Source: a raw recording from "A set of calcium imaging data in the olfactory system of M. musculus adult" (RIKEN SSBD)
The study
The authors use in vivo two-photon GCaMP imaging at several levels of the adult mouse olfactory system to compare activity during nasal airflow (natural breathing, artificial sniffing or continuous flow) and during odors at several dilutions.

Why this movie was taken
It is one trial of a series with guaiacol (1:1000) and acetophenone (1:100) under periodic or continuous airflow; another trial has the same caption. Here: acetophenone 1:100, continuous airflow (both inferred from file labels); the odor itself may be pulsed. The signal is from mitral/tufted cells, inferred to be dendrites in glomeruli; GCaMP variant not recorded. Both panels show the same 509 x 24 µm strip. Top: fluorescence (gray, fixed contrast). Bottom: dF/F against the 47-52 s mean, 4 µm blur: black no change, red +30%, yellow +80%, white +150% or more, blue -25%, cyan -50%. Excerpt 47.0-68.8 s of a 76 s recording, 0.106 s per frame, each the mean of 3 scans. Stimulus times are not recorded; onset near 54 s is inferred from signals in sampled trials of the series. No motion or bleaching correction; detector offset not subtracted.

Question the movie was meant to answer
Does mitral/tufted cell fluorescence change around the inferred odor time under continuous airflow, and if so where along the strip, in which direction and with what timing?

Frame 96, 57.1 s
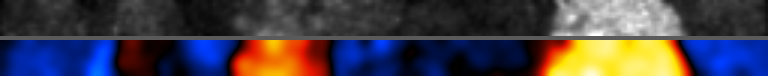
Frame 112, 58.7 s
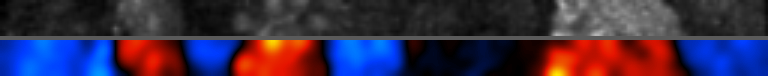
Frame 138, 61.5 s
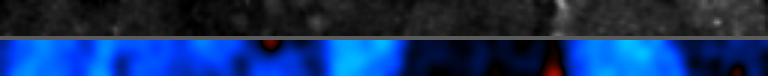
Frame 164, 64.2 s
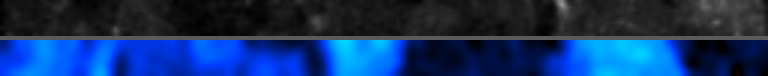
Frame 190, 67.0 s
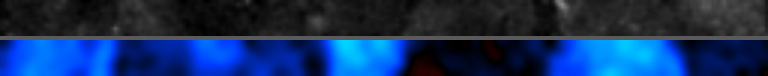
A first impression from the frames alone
Two kinds of suppression: one ignores odor offset, the other is released by it. Seen: the leader falls below baseline by about 56.9 s, deepens while other glomeruli still burst, and stays near 37-40% low from about 61 s to 68.8 s with no visible break when the bursting collapses near 60.7-61.3 s. The early patch follows a similar course after only about 1 s of excitation. The end region is low only during the odor and returns toward baseline soon after the collapse. Inference: the end region fits inhibition or input loss that needs ongoing odor or neighbour activity. The leader and patch fit a latched, self-inflicted change set by their own early excitation, such as adapted sensory input that no longer supplies airflow-driven tone, or a lasting change in the output cells.

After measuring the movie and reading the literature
Some smell modules go quiet before odor ends
In one strip of a mouse's olfactory bulb, modules that fired strongly only at the start of acetophenone dropped below their resting level while the odor was still on and stayed low for the remaining eight seconds recorded, in all three trials, while a neighbouring region dimmed during the odor and drifted back in two of the three.

Glomeruli in the mouse olfactory bulb carry a resting signal in their mitral/tufted dendrites, part of it following nasal airflow. The first reader proposed two suppressions after acetophenone: one indifferent to odor offset, one released by it. No sensory terminals, odor durations or no-odor trials are available, so cause is untested.

The leader is low before offset and still low at the end of the excerpt in 3 of 3 acetophenone movies and 0 of 3 guaiacol movies. A small drop at offset remains in its raw trace in 2 of 3 and vanishes when neighbour signal is subtracted; the left glomerulus shows the course without that drop. The patch breaks plainly at offset in 3 of 3 raw traces; subtraction nearly removes it. The end region supports the second kind less well: low during odor with later return in 2 of 3, but in the periodic trial it dips after offset, and in this movie its recovery started before offset.

Undershoot is also not confined to the leader and patch. The brightest glomerulus bursts until offset and remains 36% low at the end in both continuous-flow trials. Leader and left glomerulus undershoot after guaiacol too, to similar depth. Time-matched comparison separates the odors clearly in the patch, moderately in the leader, and not in the left glomerulus. Excluding a latch in the output cells therefore rests mainly on one glomerulus.

In the one periodic acetophenone trial, the airflow rhythm falls to 5-9% of its former size in 5 of 7 excited glomeruli, including one that burst until offset; two keep theirs. A rhythm injected at 20% would have been detected. Reduced input is the best reading, at about 0.55, with output-cell change and lasting inhibition open.

Projection and excerpting: each frame averages three scans and the strip is one plane, so out-of-focus light from bursting neighbours probably produces much of the patch ripple and break. It cannot easily produce signals below baseline. Drift is at most one pixel in the acetophenone movies. The excerpt ends 8 s after offset, so 'latched' is too strong; recovery beyond that is unseen. Dark regions may be at a floor, making lack of response to offset partly trivial.

The nearest paper opened, PMC13066794, already reports post-odor suppression of excited mouse glomeruli and release of suppressed ones; PMC8059884 and PMC4585128 point to reduced input. What remains new is suppression that starts before offset in early responders, and the fall in airflow rhythm, in one strip. The source paper was not readable.

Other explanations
1. Change in the output cells set by their own excitation (reader's second option). For: follows strong excitation; A and L undershoot to similar depth after guaiacol. Against: only C argues clearly: comparable first-second gray rise (2.0-2.3 acetophenone, 1.9-2.7 guaiacol) and longer guaiacol excitation, yet weaker undershoot in 3 of 3 guaiacol movies. Indicator saturation could hide a difference in drive. About 0.2.
2. Bulb inhibition. For: neighbours stay active until offset. Against: no release for 8 s after they stop; PMC8059884 found little suppression without reduced glutamate. Long-lasting inhibition is not excluded. About 0.2.
3. Lingering acetophenone at high-affinity receptors; a subtype of the best explanation, about 0.2 of its 0.55. Against: B, D and G bursting stops near 60.6 s.
4. Artefact, about 0.05. Against: see a check, neutral strip returns to baseline, absent with guaiacol. Bleed-through does distort patch and leader.
5. No second class: one undershoot shared by excited glomeruli, differing in when excitation ends. G and guaiacol-driven L and A support this. It is compatible with the best explanation and weakens the two-kinds claim.

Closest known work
Nearest: PMC13066794 (opened). Same: mitral/tufted dendrites in glomeruli, two-photon GCaMP, acetophenone among the odors; odor-excited glomeruli suppressed afterwards, odor-suppressed ones released, patterns lasting seconds to a minute. Differs: awake mice, 5 s odors, population statistics. Left as new, in the passages read: suppression beginning before offset in early-peaking glomeruli, and reduced airflow rhythm during undershoot.
PMC8059884 (opened): concentration-dependent adaptation and suppression below baseline, matched by glutamate input. Differs: passages read do not follow many seconds after odor.
PMC4585128 (opened): habituation after 30 s odor, nerve-stimulated responses intact, so peripheral. Differs: wide-field, tests later odor responses.
PMC6397952 and PMC6597857: search results only, not opened.

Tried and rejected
First script failed on a missing module. A true patch response to offset was set aside after neighbour regression, though the raw break stands. The same regression fails for E (R2 0.00-0.04), so E is not corrected. My first draft called the rhythm abolished and selective for early responders, said the end region repeated in both other acetophenone movies, and argued odor dependence for all the glomeruli; checks went against each and they are narrowed. Gray magnitudes depend on an unknown black point, so the rhythm was re-measured in colour dF/F. Baseline choice, 47-52 s, is shared by all trials. Ten searches used; source paper not found.

